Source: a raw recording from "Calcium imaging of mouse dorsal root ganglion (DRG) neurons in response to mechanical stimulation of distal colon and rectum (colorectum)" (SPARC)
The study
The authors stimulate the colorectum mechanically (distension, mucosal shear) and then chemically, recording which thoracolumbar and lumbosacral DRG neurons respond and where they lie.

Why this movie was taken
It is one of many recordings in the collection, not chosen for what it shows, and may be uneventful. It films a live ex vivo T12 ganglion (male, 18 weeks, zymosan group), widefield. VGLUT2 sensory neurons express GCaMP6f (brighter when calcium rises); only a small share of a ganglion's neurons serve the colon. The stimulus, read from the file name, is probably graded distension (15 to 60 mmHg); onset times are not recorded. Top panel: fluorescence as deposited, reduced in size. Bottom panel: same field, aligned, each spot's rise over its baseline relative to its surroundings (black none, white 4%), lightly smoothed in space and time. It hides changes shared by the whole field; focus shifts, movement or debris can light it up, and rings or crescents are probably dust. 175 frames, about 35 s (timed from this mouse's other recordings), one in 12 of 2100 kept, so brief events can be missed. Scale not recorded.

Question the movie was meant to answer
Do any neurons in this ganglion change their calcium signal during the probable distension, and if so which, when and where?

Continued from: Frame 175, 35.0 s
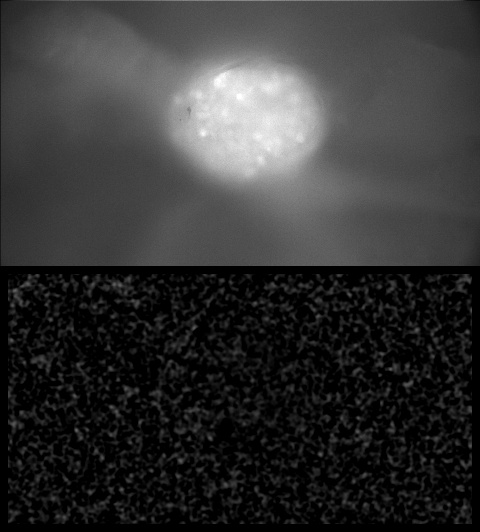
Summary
A colonic sensory neuron keeps its cell body in the ganglion. When the gut wall stretches, mechanically gated channels should depolarise its endings, and arriving spikes open calcium channels in the soma, brightening GCaMP6f until pumps and exchangers clear the calcium. Here most neurons stayed near baseline. The rises were small (about 1 to 4%) and staggered: a marginal cell at about 2 to 7 s; one interior cell three times, peaking near 4, 9 and 16.5 s; a third cell at about 9.5 to 12 s; a probably deep neuron toward the lower margin from about 8 to 20 s and again at 23.5 to 28 s; and a faint, probably deep cell in the upper interior near 17, 21.7 and 33 s. The ganglion was pulled out of position and held twice, at 18.9 to 23.4 s and, further, at 25.2 to 30.0 s, when arcs from fixed dust appeared inside and outside it. Much smaller shifts came at about 6.6 to 9 s and 14 to 17 s. By 35.0 s, no soma was strongly raised.

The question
Partly. At least four neurons probably change their calcium signal: the interior cell (4.0, 8.9 and 16.1 to 17.5 s), the third cell near the opposite margin (10.3 to 10.9 s), the deeper cell (12.5 and 24.5 s) and the marginal cell (2.6 to 5.6 s), which overlaps a dust mark and is less secure. The upper-interior cell is a weak fifth. None can be shown to respond to distension. The pulls on the ganglion probably mark the pressure steps: they recur at nearly the same times in a repeat distension recording of this ganglion, not in its mucosal-flow recordings, and they grow. Judged by them, the marginal cell and the interior cell's first burst came before any shift, and no clear, secure rise began in the two strongest holds. Motion then, as at 25.7 s, could hide real responses or mimic them, so silence there is not proof of no response.

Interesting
1. The active neurons are probably firing on their own. The third cell also fires before the tissue moves in a mucosal-flow recording of the same layer, and the interior cell bursts three times, at intervals of about five and seven seconds that do not match the pulls. I am fairly confident of the repeated firing and moderately confident that it is ongoing. Zymosan may raise it. Unstimulated recordings with the colon nerve supply blocked, in zymosan and control mice, would test this.

2. The neurons differ in time course: the third cell's transient lasts about two to three seconds, the deeper cell's about twelve. GCaMP6f in DRG somata recovers within one to two seconds (PMC6513768), so the long rise implies sustained firing or slow calcium clearance. I am moderately sure of the contrast, not of its cause. Electrical recording from the same somata would test it.

3. The ganglion's displacement may serve as a built-in record of the stimulus. Its two main holds last nearly five seconds each and grow, as expected of the 5-second, 15 to 60 mmHg steps used in earlier work (PMC6513768). I am confident of the movement and fairly confident of its source; assigning a pressure to each hold is a guess. Simultaneous pressure recording would settle it, and a calcium-insensitive reference fluorophore would reveal responses masked by motion.

